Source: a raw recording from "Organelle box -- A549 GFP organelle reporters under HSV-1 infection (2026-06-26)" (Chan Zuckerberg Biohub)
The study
Live A549 human lung adenocarcinoma cells, each well carrying one GFP-tagged organelle marker, are left uninfected or given mCherry-tagged herpes simplex virus 1 (HSV-1) at MOI 3 and imaged on a spinning-disk confocal every 3 h.

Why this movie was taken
It is one of many fields in a collection pairing organelle reporters with label-free phase, virus and DNA signals; it was not chosen for what it shows and may be uneventful. This well received virus; uninfected fields (well A5) are the control. Top left: GFP-tagged G3BP1, a marker for stress granules (maximum projection, which may not span the cells' whole depth). Top right: label-free phase reconstructed from brightfield, one plane. Bottom left: the virus's mCherry, a signal that fills infected cells, one plane. Bottom right: Hoechst (DNA), one plane. There are 7 frames, at 0, 3, 6, 9, 12, 15 and 18 h after virus was added; 0.352 µm per pixel. Cells can move, divide or detach unseen between frames. Fluorescence is reduced in size and shown at gamma 0.7 with fixed contrast; the brightest parts can saturate. Bleaching, drift and focus are uncorrected. Fields of one well may overlap and are not independent replicates.

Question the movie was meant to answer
Do the G3BP1 signal, cell shape, viral mCherry and DNA staining change over 18 h after HSV-1 is added, and if so when and in which cells?

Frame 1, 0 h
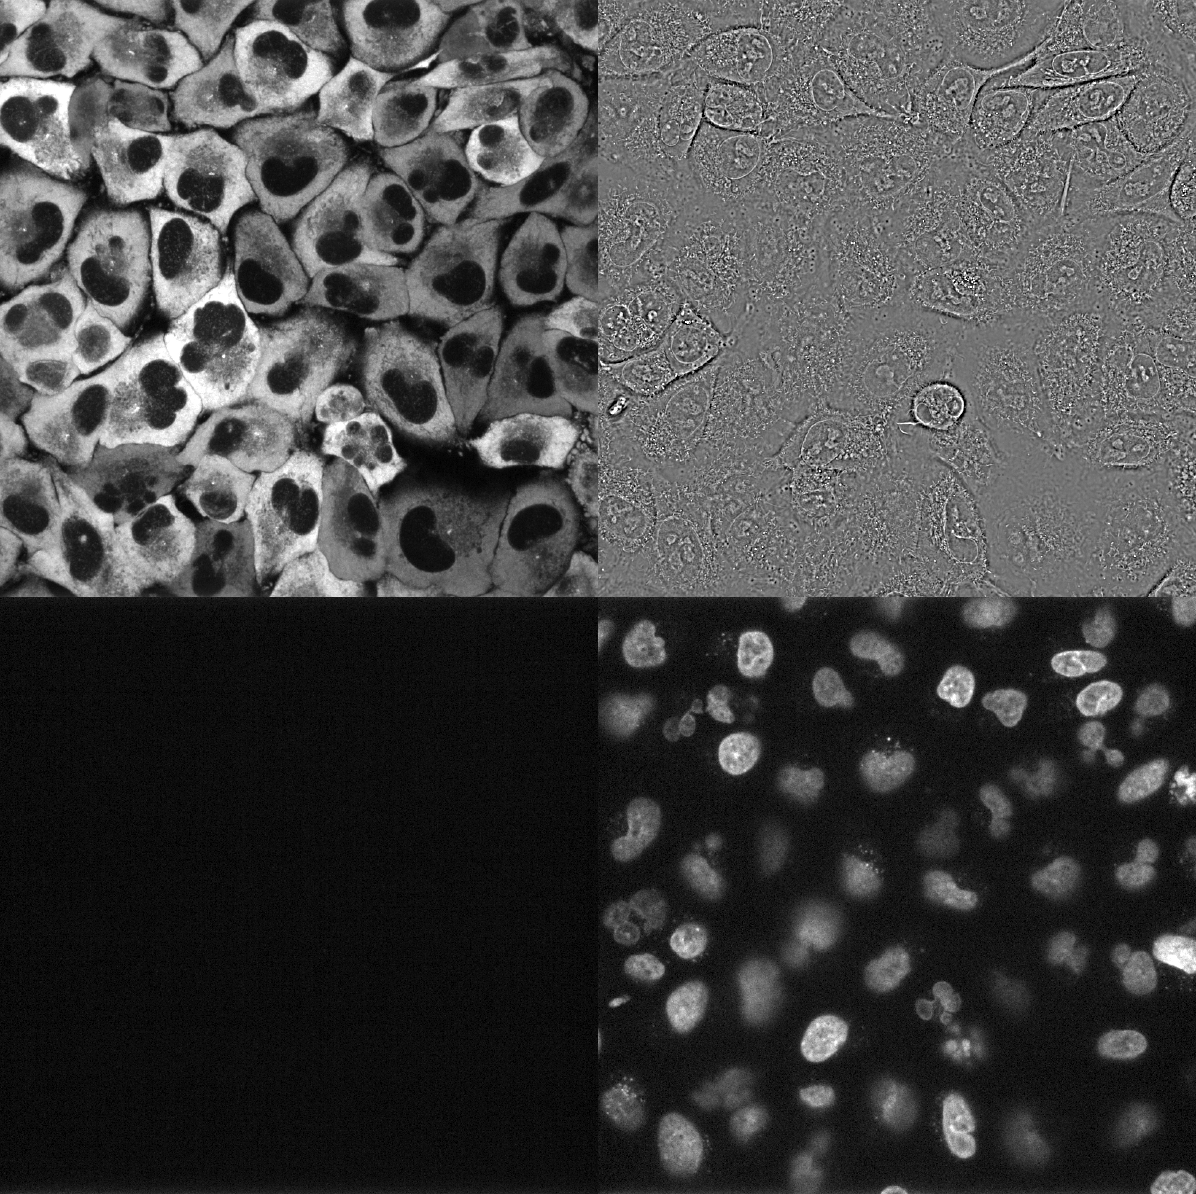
These A549 lung epithelial cells are at baseline, with G3BP1 dispersed through the cytoplasm and no sign yet of viral gene expression. G3BP1 is an RNA-binding protein. In other work, when stress kinases such as PKR phosphorylate eIF2α and translation initiation stalls, untranslated mRNA is released and G3BP1 condenses with it into stress granules. HSV-1 delivers its genome to the nucleus, and its transcripts can form double-stranded RNA that activates PKR, but viral proteins including ICP34.5, Us11 and the RNase vhs are known to blunt that response. The experiment therefore asks whether granules form, or are suppressed, as infection proceeds.

Here G3BP1 fills the cytoplasm and is largely excluded from nuclei. Its level differs between neighbours, probably through unequal reporter expression. A few cells hold isolated bright specks, too sparse to call a stress-granule response. The cells form a nearly confluent, spread sheet, with one conspicuously rounded cell that may be dividing or dying. Viral mCherry is undetectable, as expected before the virus has had time to express it. Hoechst shows mostly textured interphase nuclei, but many are lobed or split into several bodies, so this nuclear irregularity predates any viral effect and must not later be credited to HSV-1.

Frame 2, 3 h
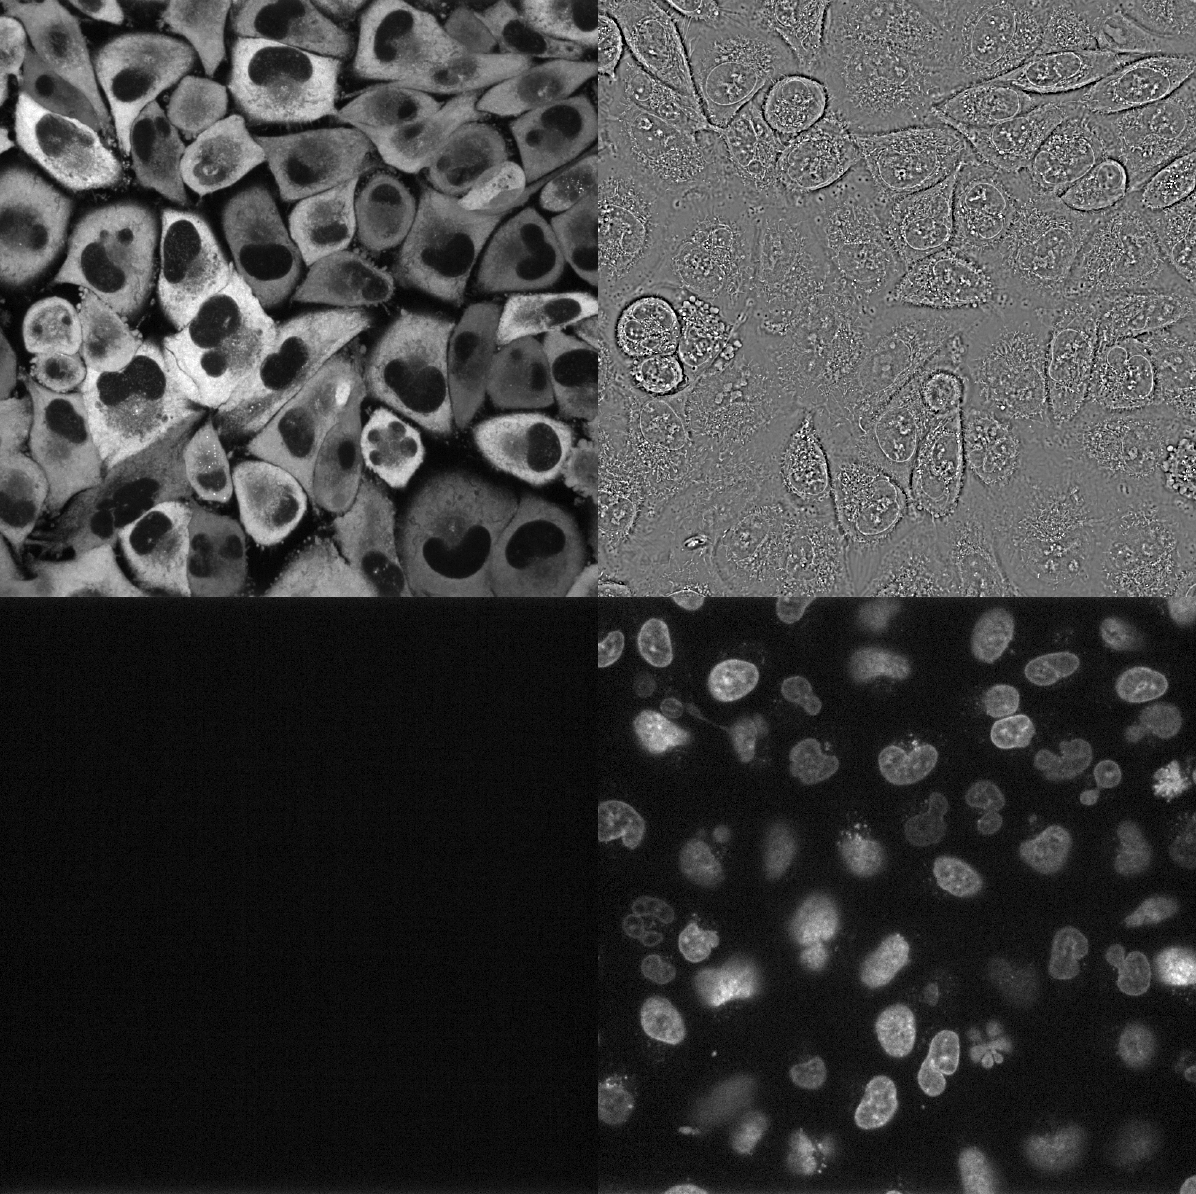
The A549 sheet is loosening. Many cells pull in their margins, leaving wider gaps, short edge fibres and small blebs, and several, including a cluster of small cells, now stand out as rounded or thicker in phase. Retraction probably reflects weakened adhesion or altered actomyosin tension. Uninfected fields of the same age do not loosen; their cells spread further into open space. An early effect of exposure to HSV-1 is therefore likelier than imaging stress, although those fields began sparser and a difference in how the wells were handled cannot be excluded.

Viral mCherry remains undetectable, so the reporter cannot yet show which cells are infected; viral genes may still be active below detection. Cytoplasmic G3BP1 falls by about 14% while uninfected fields stay within about 7%, so bleaching alone does not explain it. G3BP1 stays diffuse in nearly all cells, arguing against widespread stress-granule assembly. One small cell holds several bright puncta, possibly granules, but not evidence of a population response. Lobed and multipart nuclei persist as at baseline, with no consistent DNA rearrangement.

The conspicuous round cell from 0 h has probably left a smaller remnant on its neighbours, and its multipart nucleus then favoured death over division.

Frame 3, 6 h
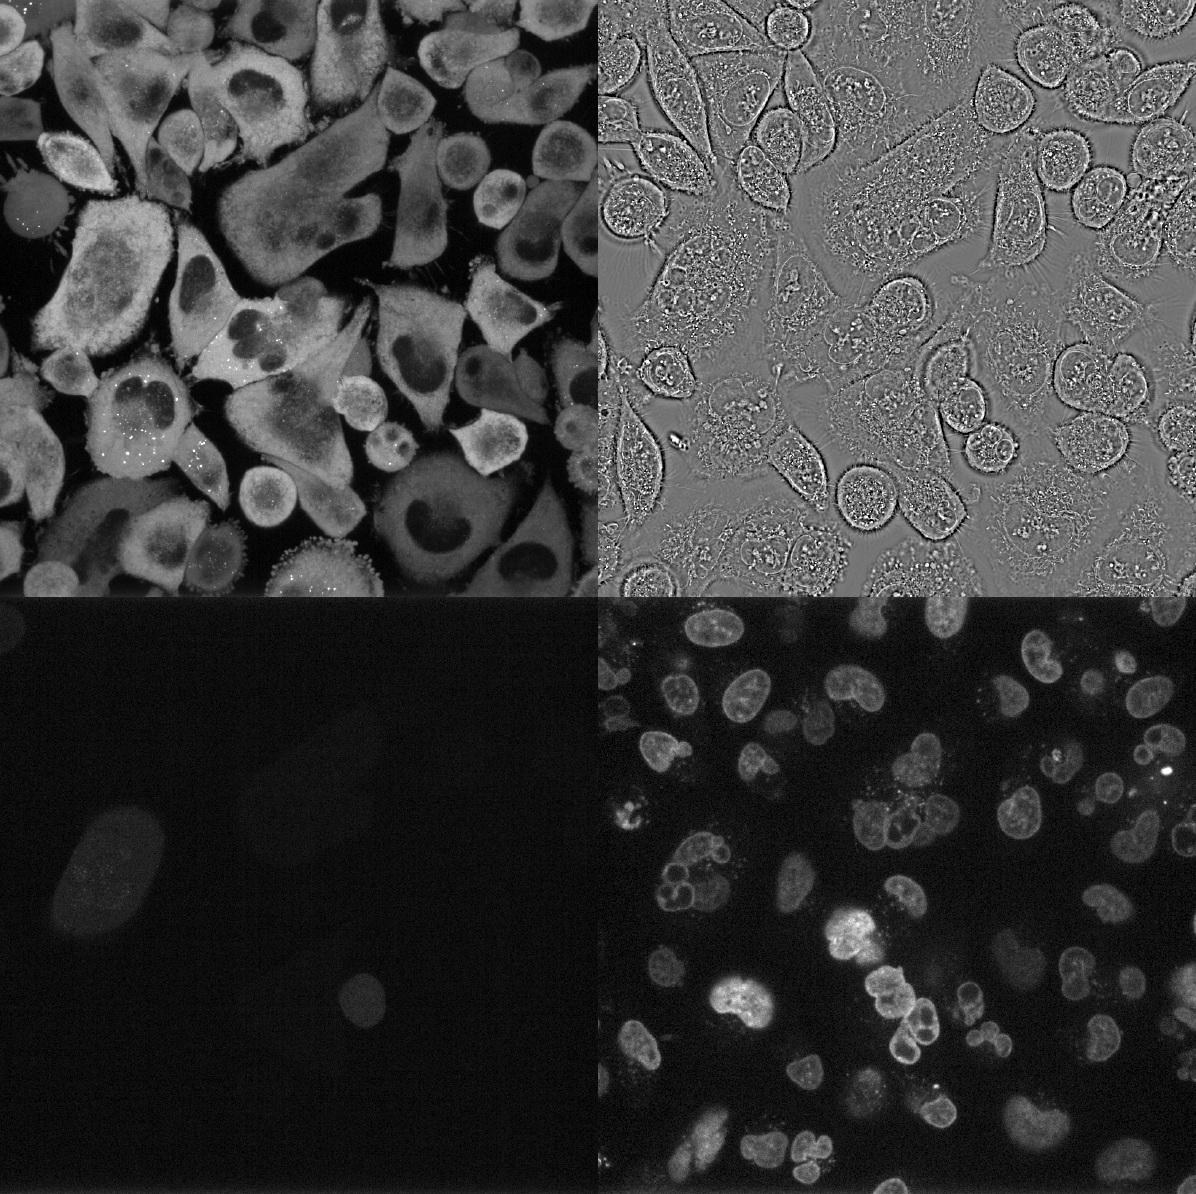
Viral gene expression has now become detectable, and some cells appear to have merged. The large central cell, about 1,800 µm² with five or more nuclear bodies, lies where separately bounded neighbours with different G3BP1 levels lay at 3 h; the reporter is now nearly uniform through its two arms. Cell-cell fusion is the simplest explanation, and the large spread cell beside it may have formed the same way. HSV-1 fusion proteins can merge cells as well as drive entry (PMC8472851), but which viral step acted here is not visible.

HSV-1 mCherry fills that large spread cell and one small rounded cell, with fainter signal in a few others, including the central one. Cells without mCherry may still be infected at an earlier stage.

G3BP1 condenses into tens of bright puncta in several cells, a clearer response than at 3 h and not seen in uninfected fields. These are probably stress granules, formed as translation initiation is inhibited. The granule-bearing cells show no clear mCherry, while the two brightest mCherry cells keep G3BP1 diffuse, which fits viral suppression but shows neither order nor cause.

Gaps widen and more cells round up, many of them mCherry-negative. The mCherry-positive cells have DNA-rich nuclear rims, possibly marginated chromatin, though similar rimmed nuclei were present at 3 h.

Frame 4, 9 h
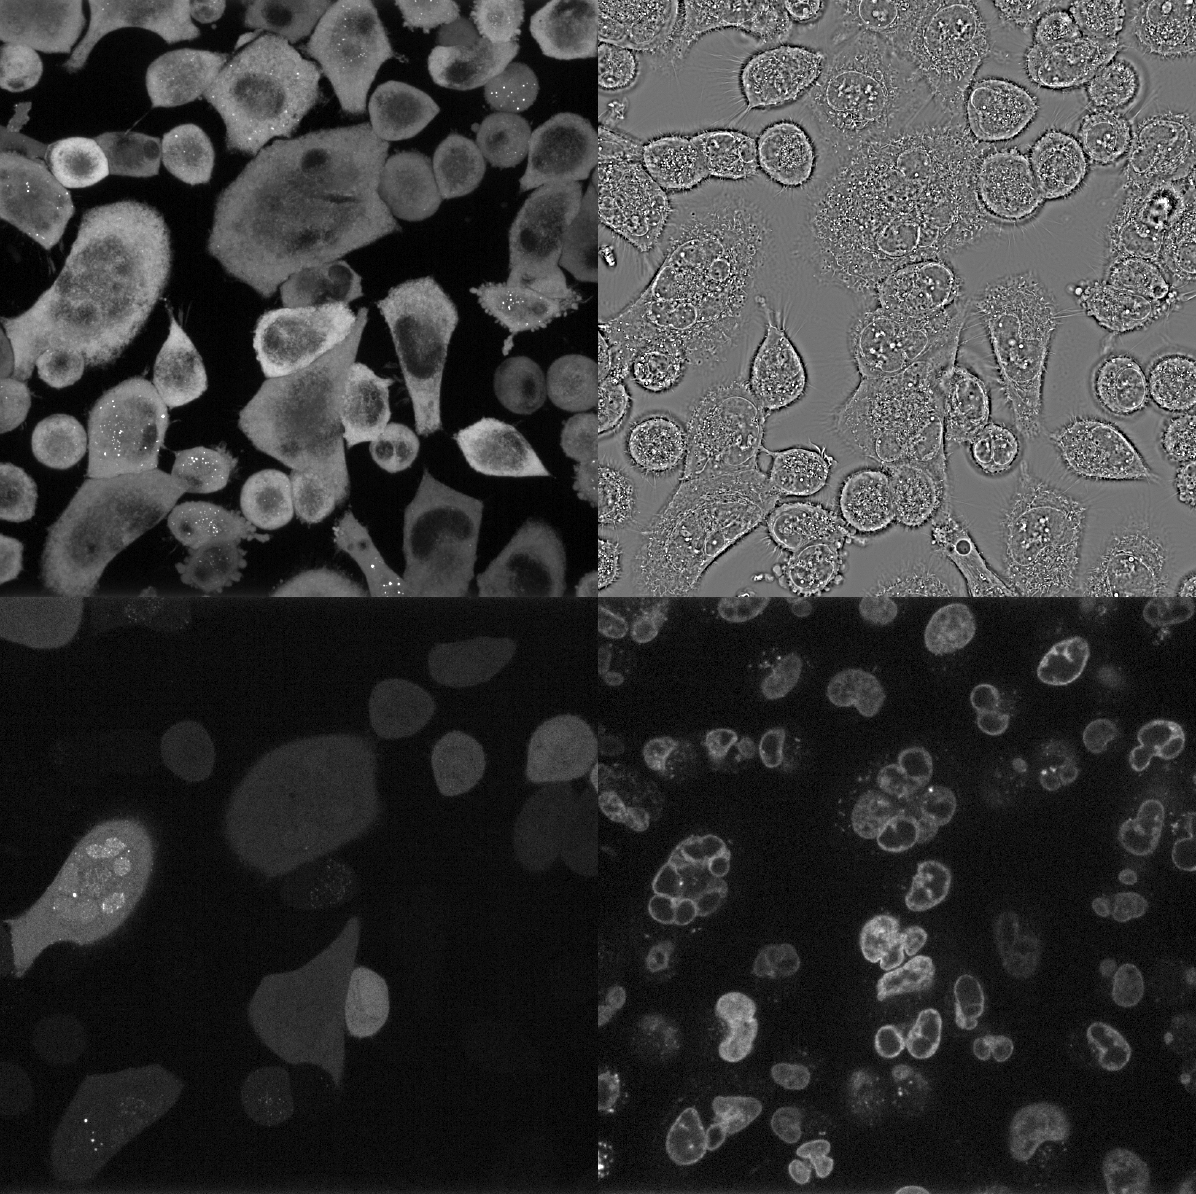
HSV-1 gene expression spreads and strengthens: mCherry now marks about fifteen cells clearly, covering some 40% of the cell area, and it brightens in the large cell already positive at 6 h. Cell-to-cell differences probably reflect uneven genome delivery and timing, since it is too early to assume second-round spread. The cleft between the two arms of the central multinucleate cell closes to a slit, as expected if it is completing a fusion.

In the large spread cell, mCherry also collects in patches inside the nuclear lobes, where Hoechst is thin and DNA lines the rims. Growing viral replication compartments, which push host chromatin outward, would explain this. Similar rims are clearer in several other nuclei, though some lack clear mCherry.

G3BP1 stays diffuse in the clearly mCherry-positive cells, while granules remain in mCherry-negative ones, including one cell that keeps them from 6 h. A compact multinucleate cell loses the granules it had at 6 h without yet showing mCherry, so detectable reporter is not needed for their loss. The inverse link strengthens and fits viral suppression, but recovery from stress, unproductive infection or bystander stress could also contribute.

Rounding and separation continue in cells with and without mCherry.

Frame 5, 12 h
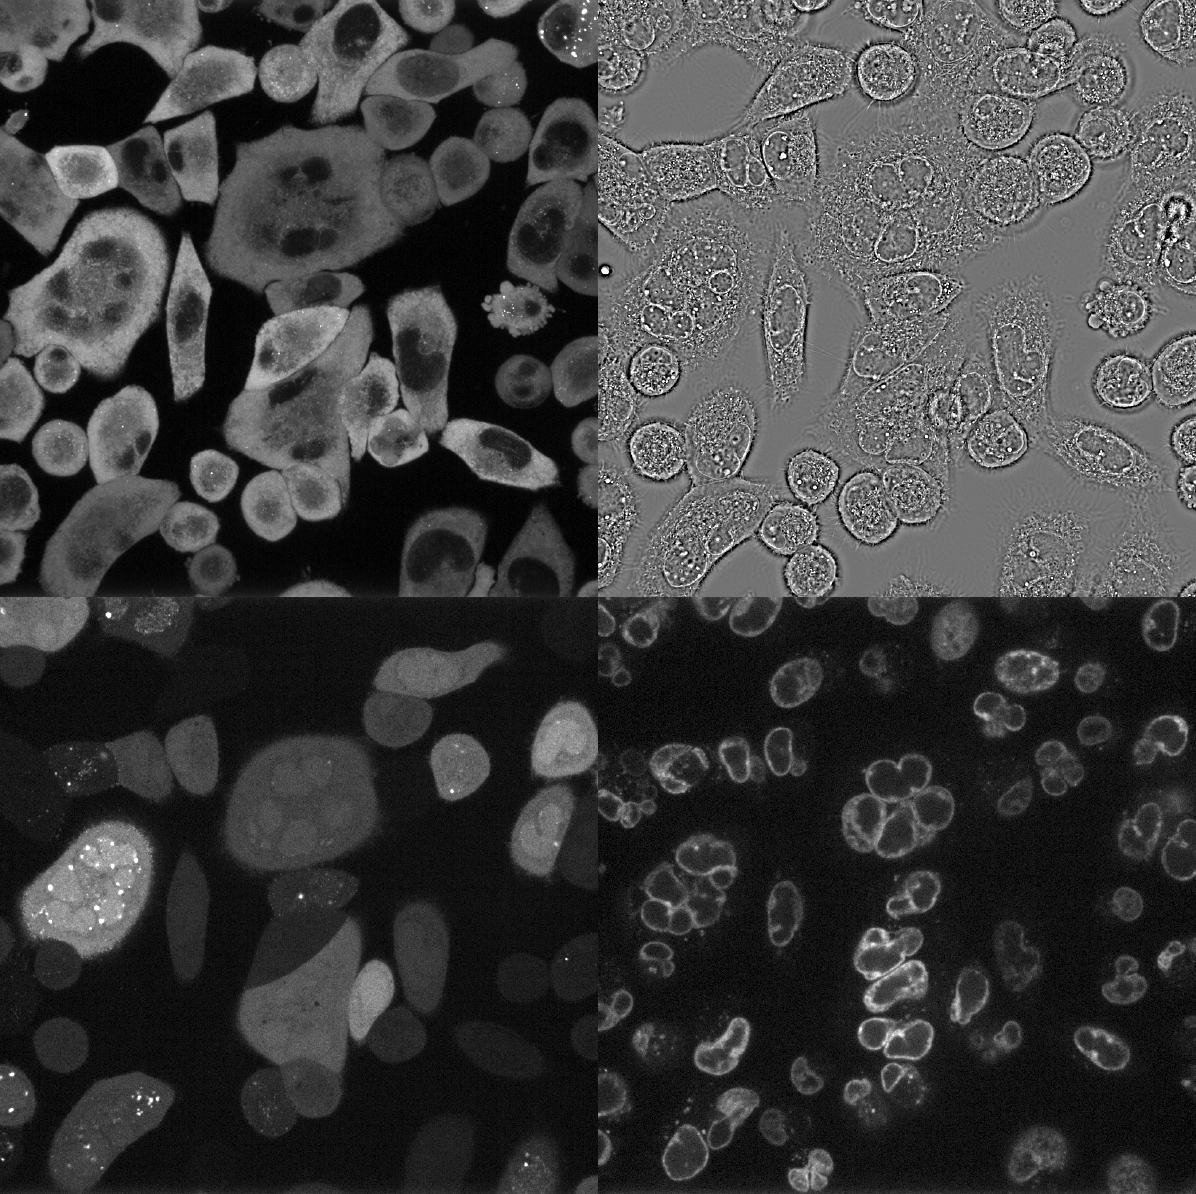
HSV-1 gene expression is now widespread: mCherry roughly doubles its count of visible cells and brightens in most already positive. The large multinucleate cell remains among the brightest and has gained many intense puncta, whose identity (assembly sites, vesicles or aggregates) the reporter cannot settle. In the central multinucleate cell, the nuclear lobes swell and hollow out, with Hoechst confined to rims and mCherry inside, consistent with replication compartments pushing chromatin outward.

Stress granules largely disperse. The spread cell that kept them from 6 h and its small neighbours lose most puncta, yet show no clear mCherry. Reporter level therefore does not explain this loss: viral suppression before detectable mCherry and recovery from stress both remain possible. Granules persist in a contracting, blebbing mCherry-negative cell, probably dying, and in one at the field's edge.

Rounding is not one-way: a teardrop-shaped cell elongates into a spindle, and two compact neighbours spread, as mCherry appears or strengthens in them.

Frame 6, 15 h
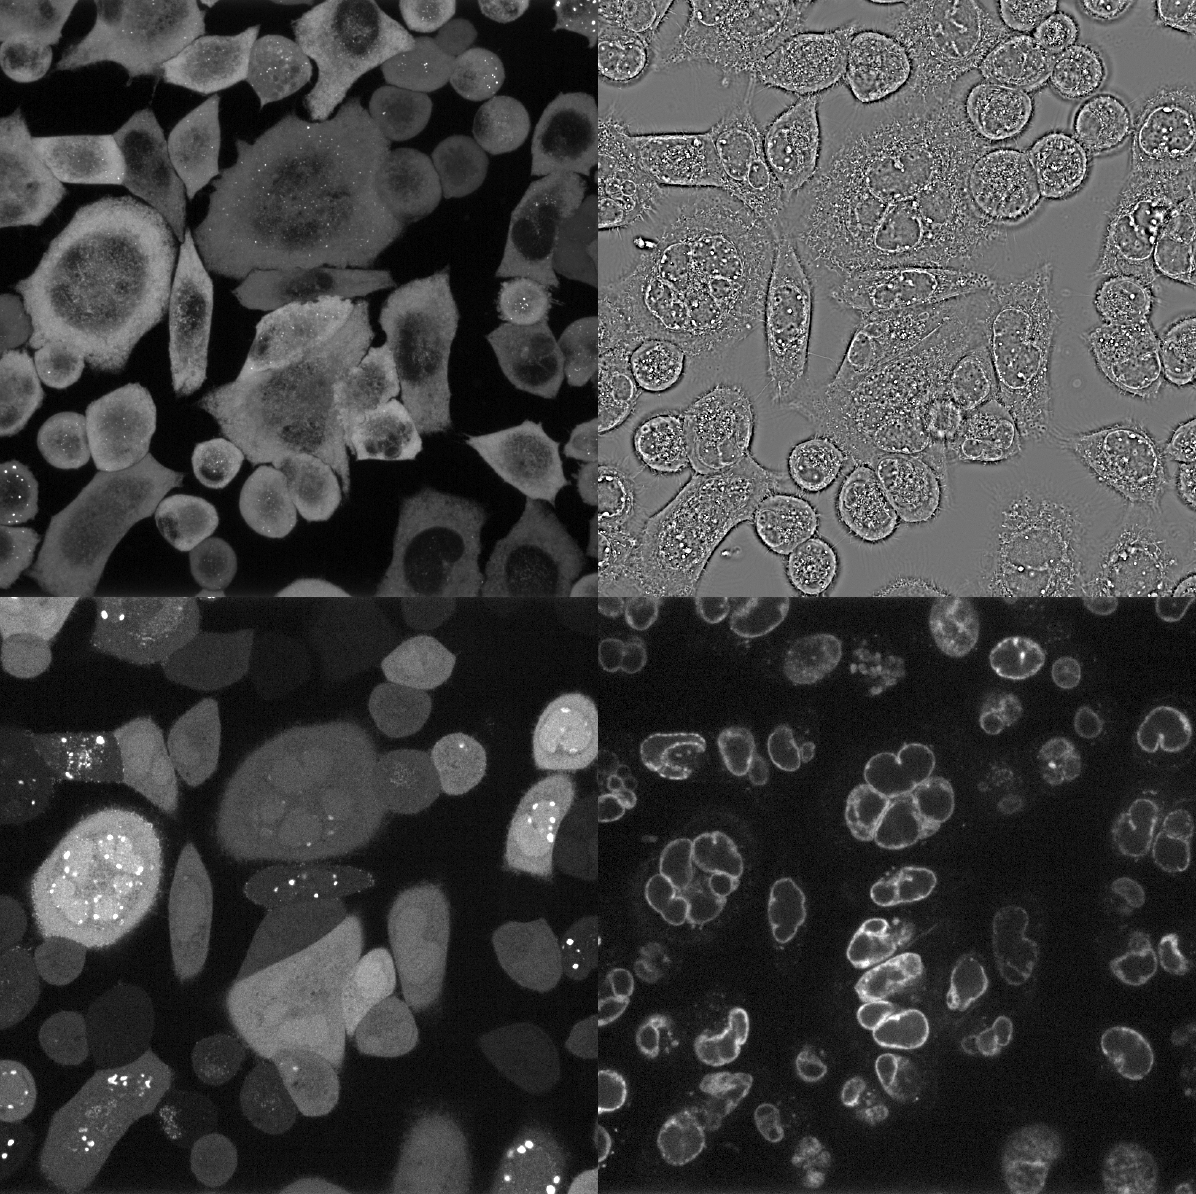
HSV-1 infection moves deeper into its late phase and reaches cells that earlier carried stress granules. The spread cell that held granules at 6–9 h and a small neighbour, both cleared of most puncta by 12 h, now show mCherry. Their granules therefore went before the reporter became visible, which fits infection that was delayed, with early viral proteins possibly dispersing granules first; recovery from stress could still have come before viral expression.

Intense mCherry puncta appear or multiply in several cells, including the elongating cell below the central multinucleate one, where they stand out against a dim background, so they do not simply track expression level. In the large spread multinucleate cell, the lobes keep their size and rimmed DNA while mCherry inside them rises by about a quarter.

G3BP1 mostly stays diffuse. Its nuclear exclusion weakens in the central cell but not in the large spread one; cytoplasm projected over the nuclei could explain this as well as entry. Fine puncta appear in some rounded cells and the central cell, and brighter ones in a strongly mCherry-positive cell at the field's edge, so suppression is not absolute.

One cell rounded at 12 h now holds a cluster of small DNA bodies that exclude G3BP1, probably micronuclei after failed mitosis, though apoptosis is possible. The blebbing cell becomes smoother but has not lysed. A tailed mCherry-positive cell retracts its tail.

